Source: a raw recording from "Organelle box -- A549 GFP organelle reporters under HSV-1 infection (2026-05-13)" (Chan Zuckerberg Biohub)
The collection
Live A549 human lung adenocarcinoma cells, each well carrying one of eight GFP-tagged organelle markers, uninfected or given mCherry-tagged herpes simplex virus 1 (HSV-1) at MOI 3, imaged every 3 h on a spinning-disk confocal. It pairs organelle, label-free, nuclear and virus signals in the same fields.

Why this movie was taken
It is one of 15 infected fields (well C3) with the Golgi marker COG8; 9 uninfected fields (well D3) are the control. It was not chosen for what it shows. Top left: COG8-GFP, maximum projection that may not span the whole cell depth. Top right: label-free phase, one plane. Bottom left: viral mCherry, which fills infected cells, one plane. Bottom right: Hoechst (DNA), one plane. Eight frames, at 0, 3, 6, 9, 12, 15, 18 and 21 h after virus addition; 0.352 µm per pixel. Contrast is fixed, fluorescence has gamma 0.7, and the brightest parts can saturate. Bleaching, drift and focus are not corrected. Cells can move, divide or detach unseen between frames; fields of one well may overlap and are not independent replicates.

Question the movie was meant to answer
Do the COG8-GFP pattern, cell shape, nuclei and viral mCherry signal change over 21 h after virus addition, and if so, when and in which cells?

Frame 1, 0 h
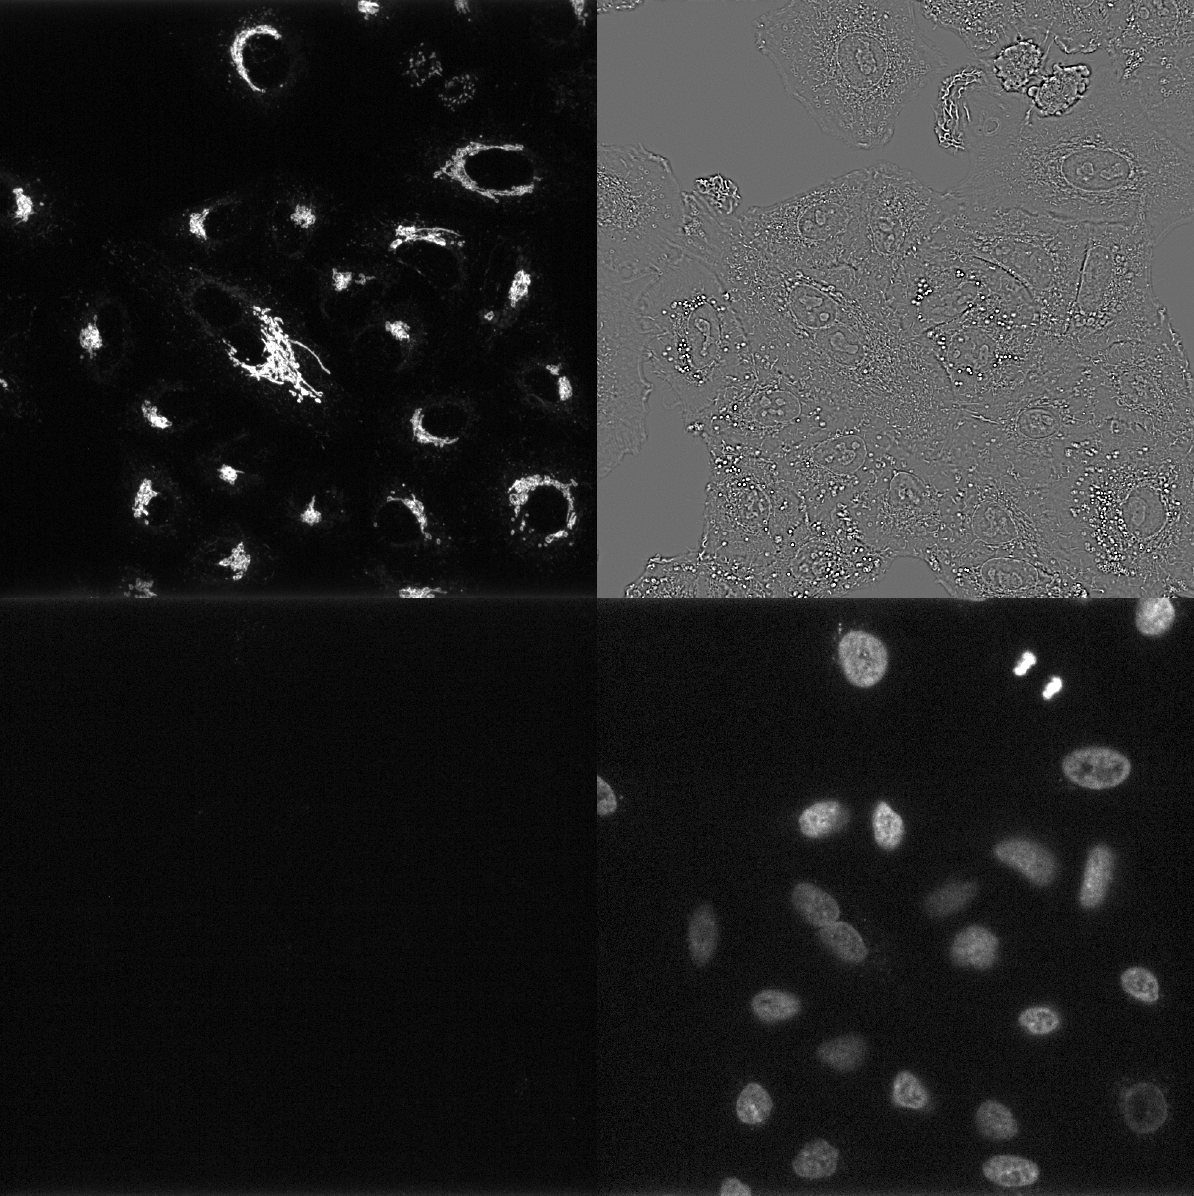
These A549 lung epithelial cells carry COG8-GFP, which marks the Golgi through a subunit of the COG complex. COG tethers vesicles that return enzymes to earlier Golgi cisternae, keeping glycosylation in order. In interphase, microtubules and dynein normally gather the stacks into a ribbon beside the nucleus. HSV-1 delivers its DNA to the nucleus, where it is transcribed and replicated, and new capsids later acquire their final envelope from trans-Golgi and endosomal membranes. In other cell types, infection often fragments the Golgi, so the experiment asks whether COG8 membranes reorganise here, and whether that follows viral expression cell by cell.

At virus addition, the cells show no viral mCherry, as expected before viral genes are expressed. Most hold a compact COG8 cluster against one side of the nucleus, but larger, spread cells have crescents or near-rings around it, and two closely apposed nuclei, probably in one binucleate cell, share an extensive ribbon network. Golgi shape therefore already varies without infection. Two rounded sister cells are finishing mitosis: their condensed chromosome sets have separated and their COG8 is scattered in puncta, the normal mitotic Golgi disassembly. Elsewhere cells are flat, with oval nuclei and clear nucleoli; several contain abundant refractile granules, possibly lipid droplets.

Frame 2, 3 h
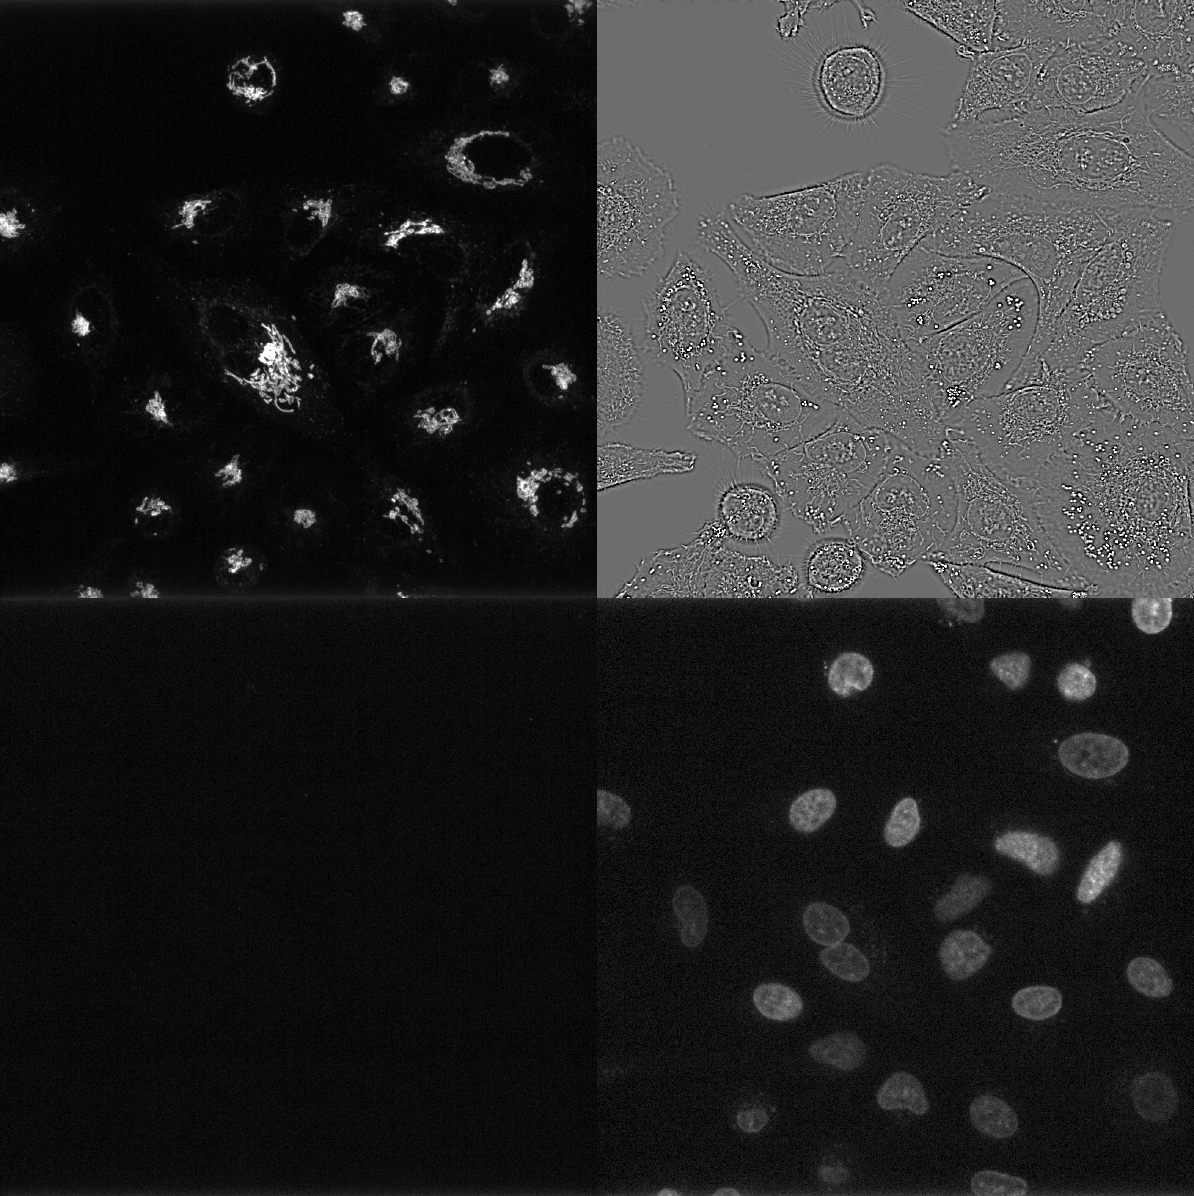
The two mitotic sisters have completed division: their chromatin has decondensed into separate nuclei in flattened daughters, and each has gathered its scattered COG8 into one compact cluster. Golgi reassembly therefore still works three hours after virus addition.

Three previously flat cells have instead rounded up. The large isolated one has pulled in its spread margin, leaving radial retraction fibres, and its COG8 crescent has drawn into a tight mesh around a smaller nucleus, with the brightest part at a nuclear notch. None shows condensed chromosomes, although the lower two nuclei are dim and probably partly out of plane. Early mitotic rounding is possible; so is virus-induced loss of adhesion, which HSV-1 can cause early. Viral mCherry remains undetectable everywhere, so infection cannot be assigned to these cells, though it is not excluded.

Among spread cells, the large lower cell's near-ring has become more broken into clumps, while others keep compact clusters or ribbons. The binucleate cell retains its network, so there is no uniform Golgi response yet.

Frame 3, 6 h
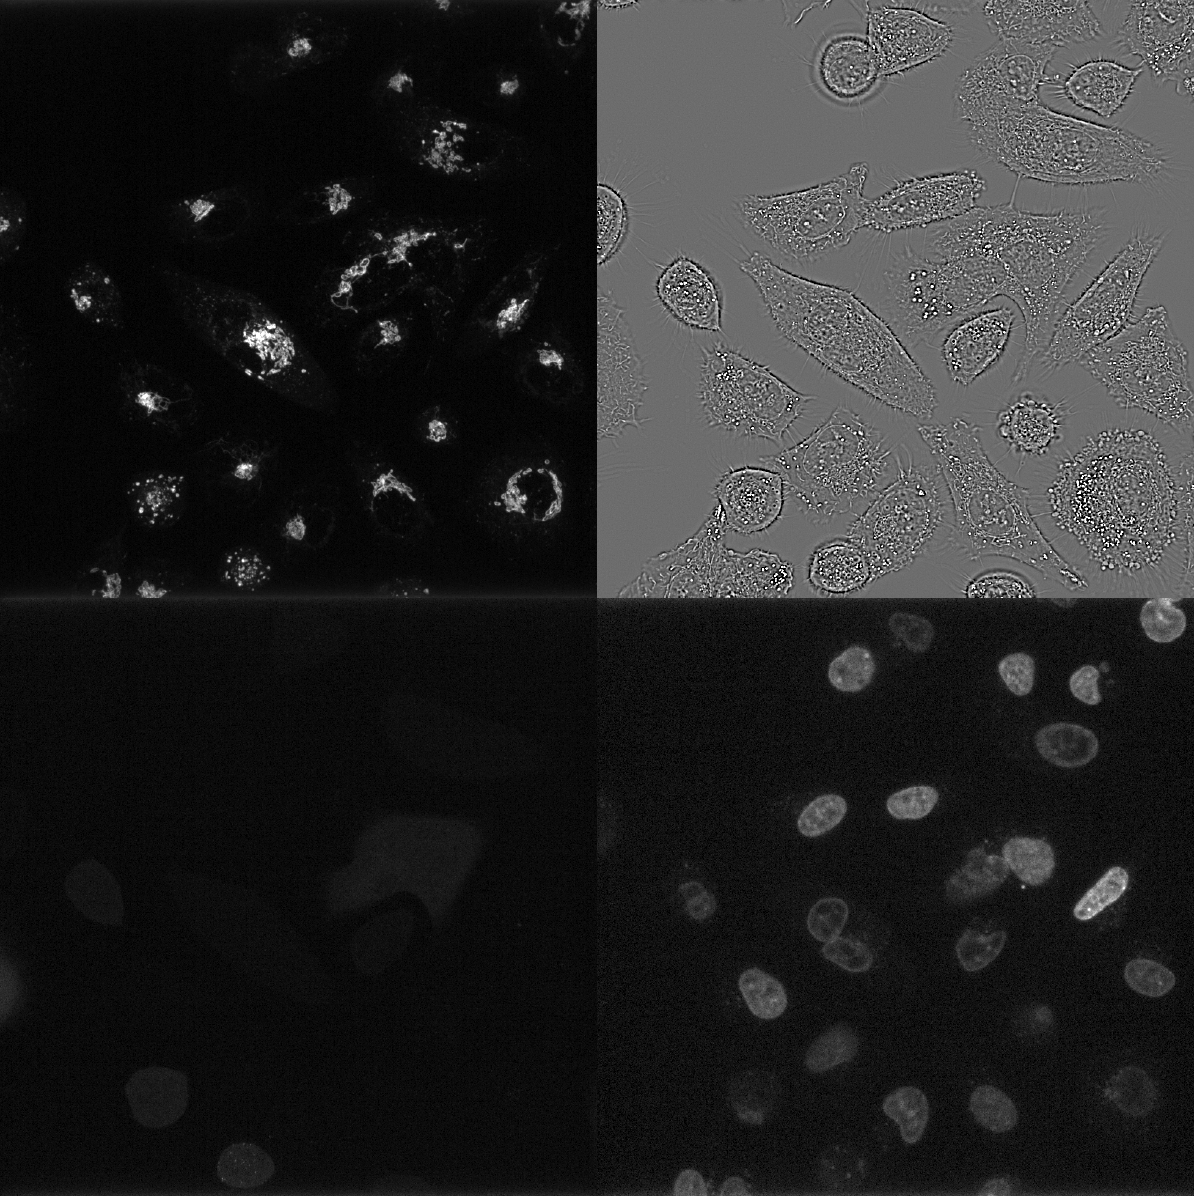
Viral gene expression is now detectable, although unevenly: mCherry fills several cells, with weaker signal in others, including the binucleate cell. In some of these, Hoechst concentrates toward the nuclear rim, consistent with viral replication compartments displacing chromatin.

The two lower rounded cells are mCherry-positive, and their COG8 has scattered into puncta without visible condensed chromosomes. That favours virus-linked Golgi breakup over mitosis, though both nuclei are dim. COG8 also breaks into shorter pieces in the binucleate cell and the large upper cell, whose near-ring has collapsed to one side. Other weakly positive cells keep compact clusters, so dispersal varies. The isolated rounded cell keeps its nucleus but has nearly lost COG8, perhaps through damage or leaving the projected depth.

Many cells retract and lose neighbours, some without detectable mCherry, so early infection or stress may precede the reporter. Two neighbouring nuclei now share one mCherry-filled outline and an almost continuous COG8 chain, suggesting possible cell fusion, though overlap remains possible. The lower large cell's clumps have rejoined into an arc, so its earlier breakup was not lasting.

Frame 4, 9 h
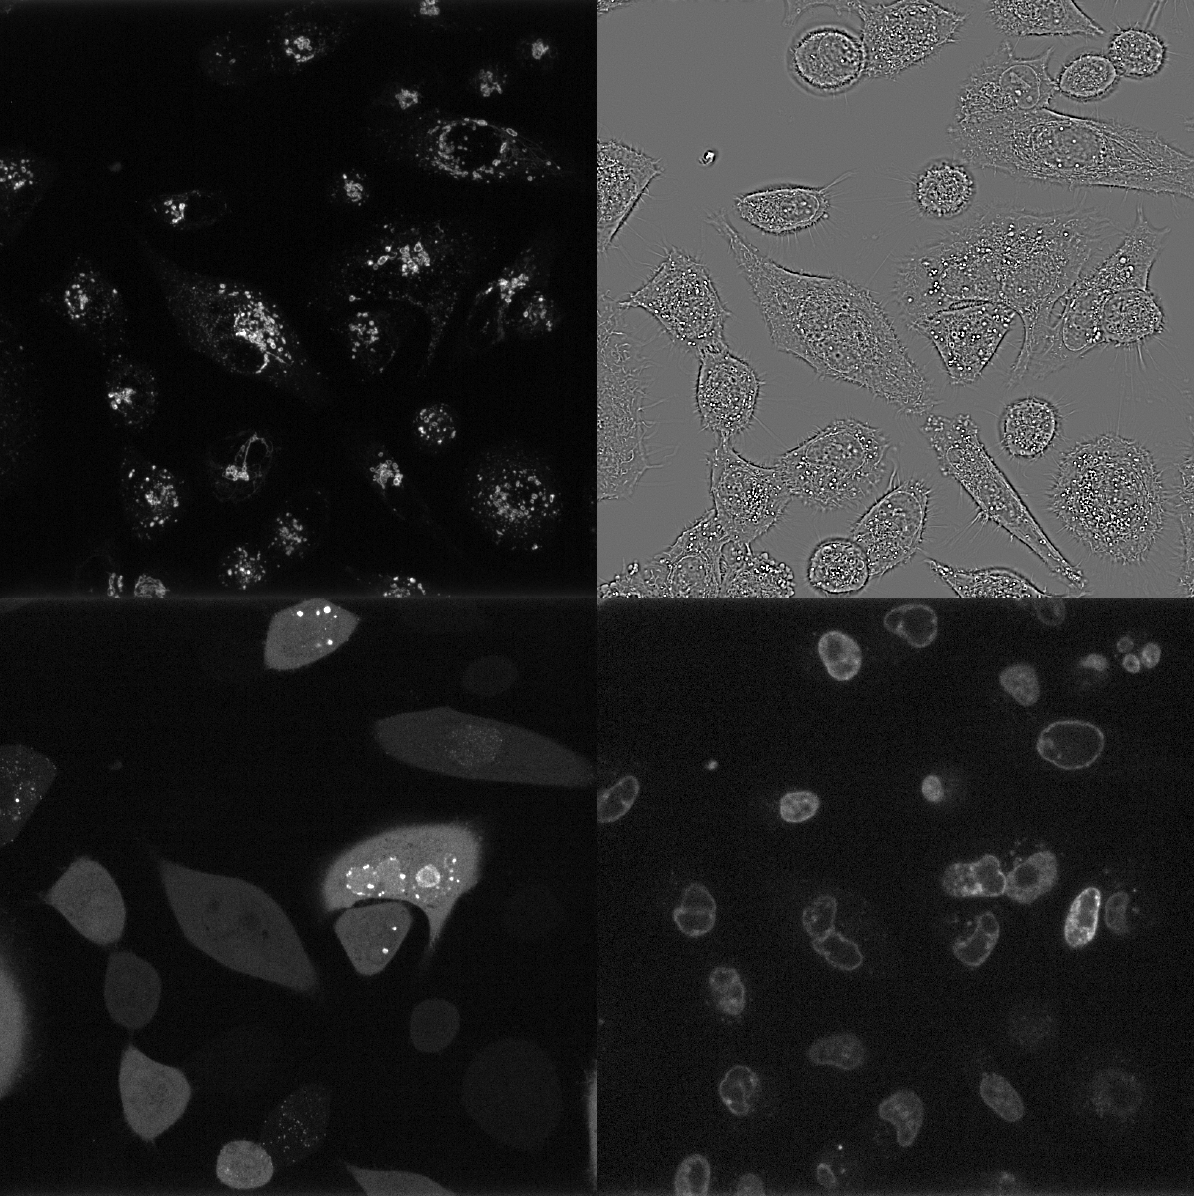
Infection now moves into strong viral expression: mCherry rises sharply in cells that were weak at 6 h and appears in others, though several remain negative. In the large upper cell, Hoechst is reduced to a thin nuclear rim while fine mCherry specks fill the interior, consistent with replication compartments pushing host chromatin aside; the binucleate cell and the punctate cell at the top edge also show Hoechst rims. In the possibly fused cell, bright puncta lie in and around both nuclei, and in one nucleus an mCherry ring lines a Hoechst-poor pocket, probably the edge of a replication compartment. The puncta could be viral assembly sites or protein aggregates; the tagged protein is not specified.

Golgi breakup spreads alongside this. The fused cell's COG8 chain breaks into clumps, the binucleate cell's network breaks into globules, and the lower large cell's arc becomes dispersed puncta at only weak mCherry, so breakup does not require high expression. Some negative or barely positive cells keep clumps or a loop.

One lower rounded cell has re-spread with COG8 still scattered, so rounding alone cannot explain dispersal. The isolated rounded cell, whose mCherry is only just above background, again shows faint COG8 puncta, making complete loss at 6 h unlikely.

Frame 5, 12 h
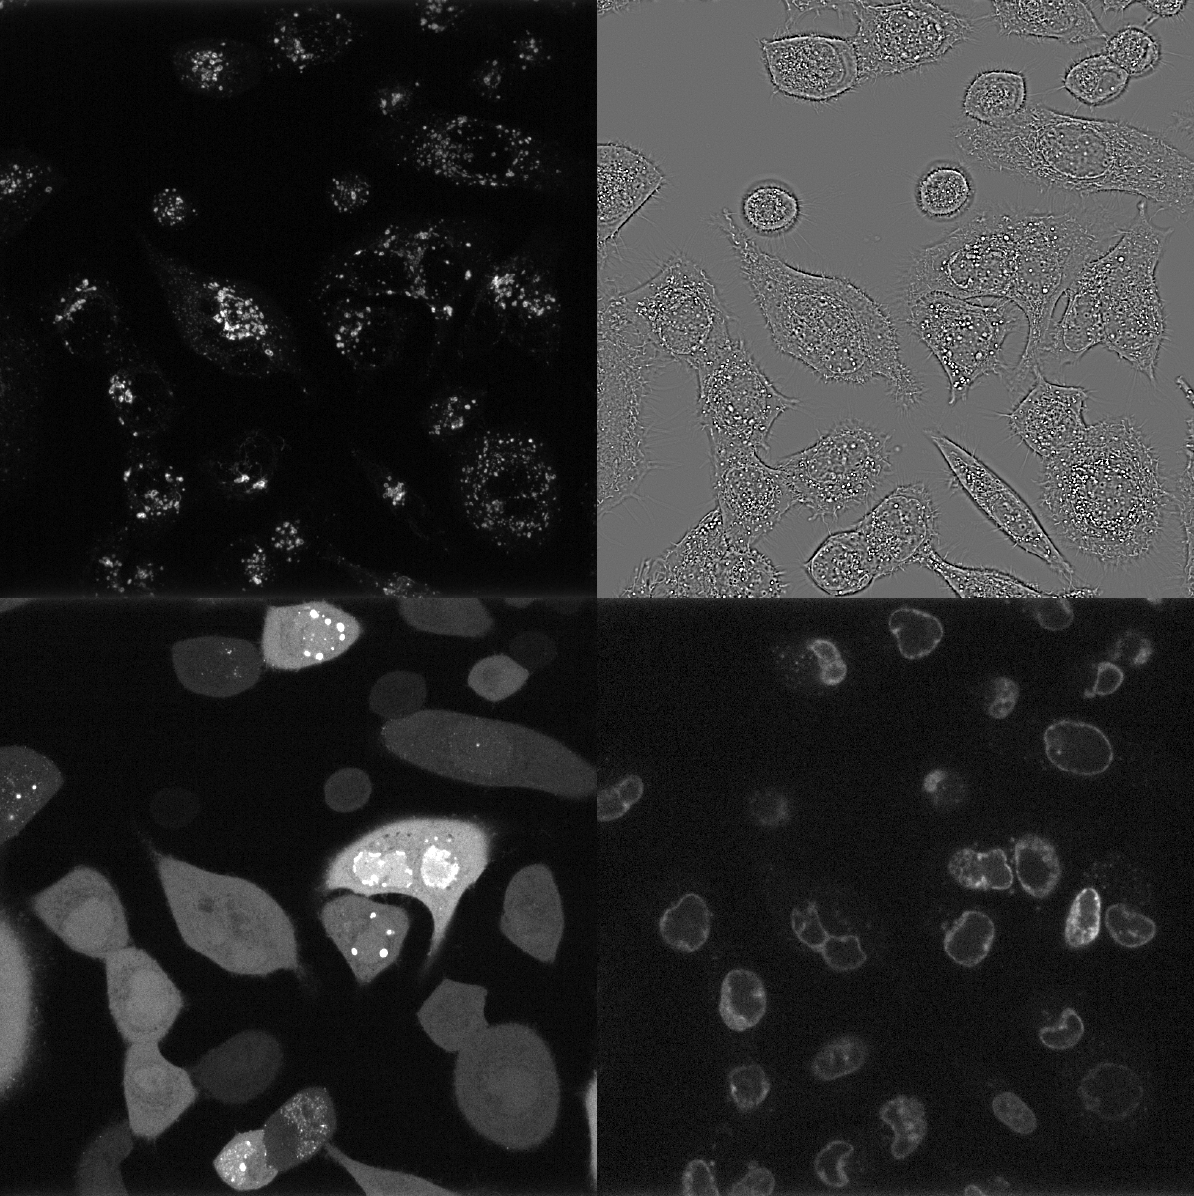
Infection is now entering its late phase in most cells, and both nucleus and Golgi are being reorganised. mCherry rises broadly. In the left-hand chain of cells it becomes brighter in the nuclei than in the cytoplasm, and in the probable fused cell the nuclear ring and puncta become two almost filled nuclei. Hoechst thins to a rim in more nuclei, including the lower large cell's, whose nuclear outline grows from about 275 to 380 µm². This fits expanding replication compartments; in infected Vero cells nuclei also enlarge by 12 h (PMC6832731).

The large upper cell's perinuclear COG8 loop breaks into fine scattered puncta at only modest mCherry, again showing that breakup does not track reporter level. The cell between the left-hand chain and the slender cell reduces its COG8 loop to clumps and faint threads as weak mCherry rises, while its chromatin is still textured. The neighbour touching the lower large cell, rounded with scattered COG8 at 9 h, re-spreads with a crescent nucleus already rimmed by Hoechst. The binucleate cell keeps coarse, clustered globules, while the slender, mCherry-negative cell stays compact.

The isolated rounded cell re-spreads, regains clear COG8 puncta and becomes clearly mCherry-positive, so it was neither dying nor uninfected. Another cell rounds with barely detectable mCherry, suggesting that rounding is often an early, reversible phase, probably from transiently weakened adhesion.

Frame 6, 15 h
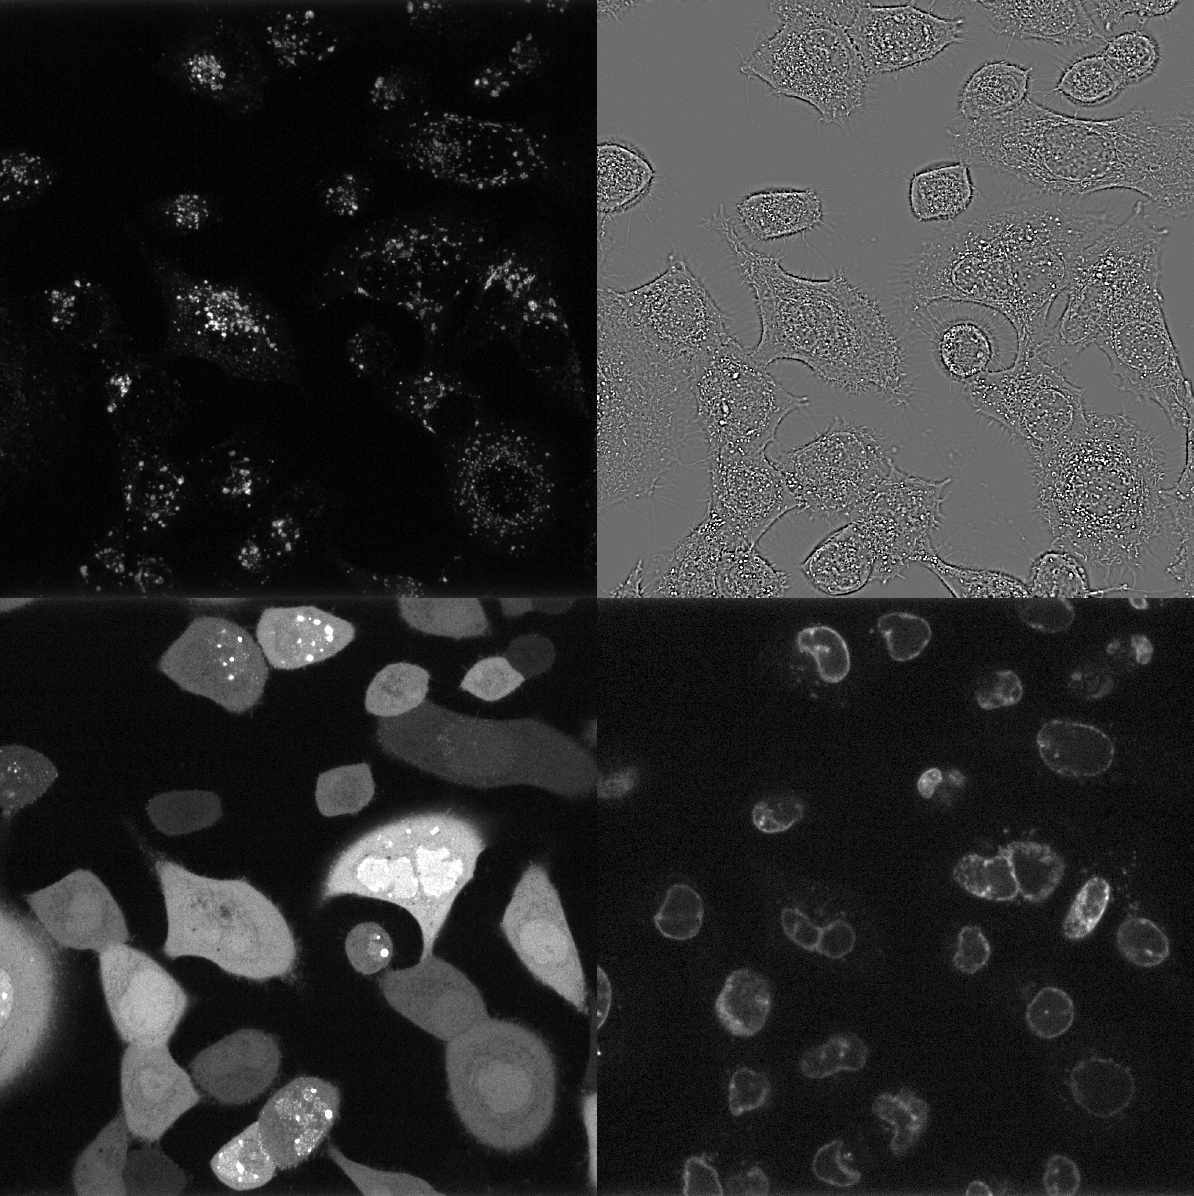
Late infection deepens, and nuclear remodelling advances at different speeds from Golgi breakup. The neighbour touching the lower large cell now has a round nucleus with a thin Hoechst rim and slight nuclear mCherry enrichment, up from a rimmed crescent at 12 h. Its COG8 had scattered by 9 h, when its nucleus was out of focus, so which came first cannot be read there. The cell between the chain and the former slender cell is clearer: its COG8 loop is gone, leaving globules, while its chromatin keeps internal foci and only a partial rim, so there Golgi breakup runs ahead of full margination. The lower large cell and the cell at the right margin also concentrate mCherry in the nucleus. In the fused cell, the two filled nuclei press together while COG8 becomes finer and dimmer.

The binucleate cell's coarse globules spread into smaller puncta as mCherry rises, suggesting delayed rather than resisted dispersal. The large upper cell gains no more mCherry despite its scattered COG8.

Adhesion changes in both directions. The cell rounded at 12 h begins to flatten as mCherry rises, whereas the punctate cell beneath the fused cell rounds up, its nucleus shrinks and its COG8 fades: probably late injury rather than early rounding. The slender negative cell has left its position, perhaps for the lower field edge.

